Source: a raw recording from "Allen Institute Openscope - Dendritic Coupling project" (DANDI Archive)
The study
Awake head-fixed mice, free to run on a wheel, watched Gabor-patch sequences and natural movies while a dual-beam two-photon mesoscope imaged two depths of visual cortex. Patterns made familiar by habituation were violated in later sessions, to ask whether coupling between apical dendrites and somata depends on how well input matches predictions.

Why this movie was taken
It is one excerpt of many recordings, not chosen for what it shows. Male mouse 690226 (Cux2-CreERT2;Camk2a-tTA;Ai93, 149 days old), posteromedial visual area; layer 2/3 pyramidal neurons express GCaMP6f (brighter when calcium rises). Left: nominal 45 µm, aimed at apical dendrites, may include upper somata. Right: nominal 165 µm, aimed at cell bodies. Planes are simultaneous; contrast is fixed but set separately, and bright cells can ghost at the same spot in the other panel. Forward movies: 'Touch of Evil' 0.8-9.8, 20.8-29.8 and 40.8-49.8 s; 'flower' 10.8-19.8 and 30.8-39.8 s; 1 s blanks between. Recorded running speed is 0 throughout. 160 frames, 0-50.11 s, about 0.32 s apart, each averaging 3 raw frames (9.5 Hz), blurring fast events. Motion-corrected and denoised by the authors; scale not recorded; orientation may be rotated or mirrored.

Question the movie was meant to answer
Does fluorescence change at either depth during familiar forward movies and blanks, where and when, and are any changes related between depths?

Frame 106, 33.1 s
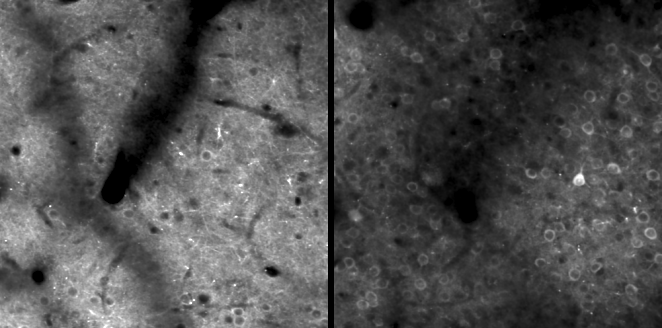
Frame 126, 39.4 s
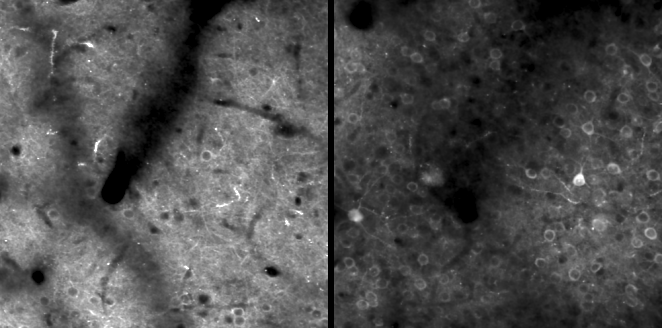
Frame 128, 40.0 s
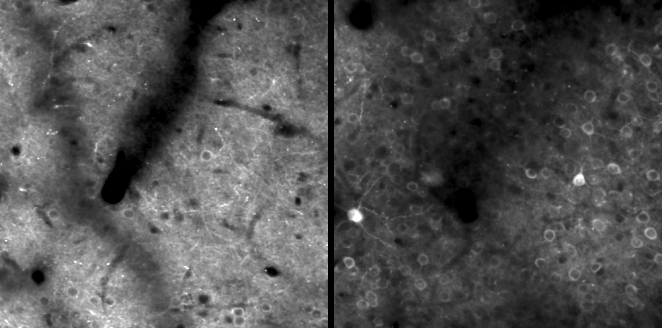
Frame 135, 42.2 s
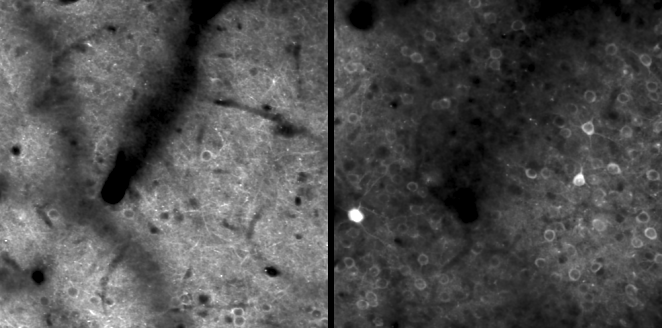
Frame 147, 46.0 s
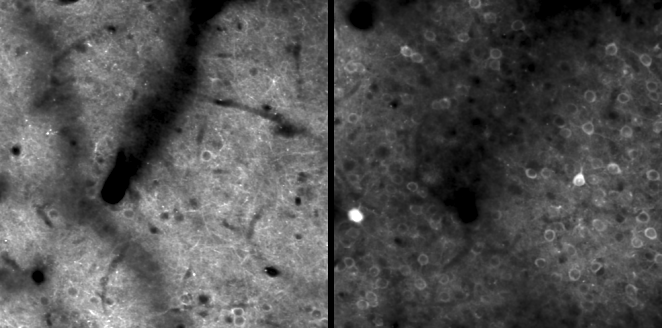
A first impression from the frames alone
Upper process is weakly recruited in one burst and strongly about 3 s later. Seen: at about 36.2 s the deep soma and neurites light clearly but the shallow process rises little. At 39.1-39.4 s all three light strongly. Established: back-propagation into apical dendrites depends on spike number, inhibition and dendritic state. Inference: this could be graded coupling within one cell, the quantity the study asks about. Ownership of the process is untraced, and a smaller burst could explain it.

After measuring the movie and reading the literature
Upper dendrites brighten little in one burst
In one nerve cell beside a blood vessel, a calcium burst lit the cell body and its deep branches but barely two upper branches that lit strongly in a burst 3 seconds later; this is one event in one cell, and that the upper branches belong to it is inferred, not traced.

What could not be done comes first. The trunk was not traced, raw-rate data were not available, and the cell is almost silent in the two other sessions opened. Everything below concerns one cell and six large bursts.

The first reader's contrast is real. At 36.2 s the soma beside the vessel reaches 63% of its 39.4 s rise, while the two shallow pieces reach only 23% and 5%. Other ways of measuring give 22-26% and 5-11%. Frames do not shift, background texture holds, the resting shallow process is still visible just before the weak burst, and nothing bright lies below it to make a ghost. Window averages agree with peaks, so frame phase is not the cause, but the authors' denoising cannot be excluded.

In whole regions the deep neurites looked brighter at 36.2 s than at 39.4 s. Small boxes along them gave ratios from 0.5 to 2.5, and another soma in line with one of them fires at exactly 36.2 s. So I claim only that the deep branches were about equal while the shallow ones nearly failed. A burst uniformly smaller everywhere does not fit. A smaller burst with a steep apical threshold fits better, and shallow against soma over the large bursts alone does not exclude it. Against that, shallow signal per somatic signal was lowest at 36.2 s in all eight events examined, including two with smaller somatic rises.

Ownership is inferred. Seeding on the shallow pieces reveals one soma and its radial arbor, and seeding on a deep neurite returns the shallow pieces. The soma footprint stays the same, and soma and shallow pieces rank alike across bursts. However, the deep neurites do not follow the soma and even tend the other way, which a simple one-cell picture does not predict. Some may belong to a co-active neighbour.

I favour one cell with variable apical recruitment (about 0.45), then mixed ownership (about 0.25), then a fixed steep threshold (about 0.22). Cause is untested: spike number, inhibition, branch failure and synaptic input all remain.

The record asks the coupling question without reporting this cell, and the predecessor paper did not image both compartments in the same neurons. The nearest result read is in layer 5 of V1, where about 40% of somatic events fade toward the tuft. Branch-specific events in layer 2/3 and branch failure in slices are also known. This is an ordinary but clean-looking example of a known kind.

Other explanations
1. Smaller burst with a steep but fixed apical threshold (about 0.22). For: 36.2 s is the smallest large burst; a line through the other five predicts sh1 0.284±0.147 (seen 0.115, within error) and sh2 0.275±0.099 (seen 0.024, 2.5 SE, 3 df). With deep branches only about equal in small boxes, saturated deep signals would fit too. Against: sh1 at 22.4 s rises as much with less than half the soma rise, and sh2 per soma at 46.0 s is higher.
2. Mixed ownership (about 0.25), strengthened by new tests. For: deep neurites do not follow the soma (rho -0.26 to -0.66 for rises; neuR -0.89, p 0.02 for absolute peaks), so some may be another co-active cell's; a neighbouring soma at (408,98), in line with neuL, passes the 0.25 threshold only at 35.9-36.2 s, so it may inflate neuL, though a spot between them shows no clear rise. At 32.6 s neurites peak one frame before shallow pieces and soma. Against: radial arbor, single footprint, peaks within one frame in all six bursts.
3. Focus or motion (about 0.03): shifts and texture stable, resting process visible; shifts of about 1 um not excluded.
4. Crosstalk (below 0.02): deep pixels under sh1 stay at 2566-2734 units, ghost slope about 0.14.
5. Averaging, denoising or excerpting (about 0.05): projection is not involved, planes are single. Window means agree with peaks (sh1 0.22, sh2 0.05), so 3-frame phase is unlikely, but the authors' denoiser could weaken a very brief dim event. The excerpt limits the sample to six large bursts.

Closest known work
Nearest: PMC6974354 (passages read). Layer 5 V1 neurons imaged at soma and tuft; about 40% of somatic events attenuate toward the tuft, more often small ones. Same: soma event with weak apical signal. Differs: layer 5, GCaMP6s. It warns that contamination from other labelled neurites can mimic local events and that GCaMP6f biases coupling measures.
PMC6821494 (passages read): layer 2/3 motor cortex, soma with basal and apical dendrites; most events global, some branch-specific.
PMC8979587 (passages read): layer 2/3 slice; back-propagating spikes fail to raise calcium in some branches, while a 5-spike burst often can.
PMC9233502 (passages read): layer 2/3 tuft and basal dendrites change differently after learning; anaesthetised mice.
PMC10860604 (passages read): different cells for the two compartments; discusses context-dependent coupling in layer 2/3.
Left as new: only a simultaneous two-plane example in layer 2/3 of an awake mouse's area PM.

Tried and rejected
My first version claimed that the deep neurites went the opposite way; withdrawn to 'about equal' after checks. sh2 as a separate cell: not the default, tracks sh1 at r 0.98 over six bursts. neuL as a dendrite of the bright cell at (355,213): local signal only 0.025-0.038 when that cell is bright. Two overlapping somata: no sign. Automatic deep-shallow pair search in three movies: tight and loose pairs, but ghosts and ownership unresolved, so no rate is claimed. Other sessions: cell silent. Neighbour (408,98) firing alone, which would test neuL contamination: it never passed threshold at another time. Linear values assume the stated contrast and gamma.

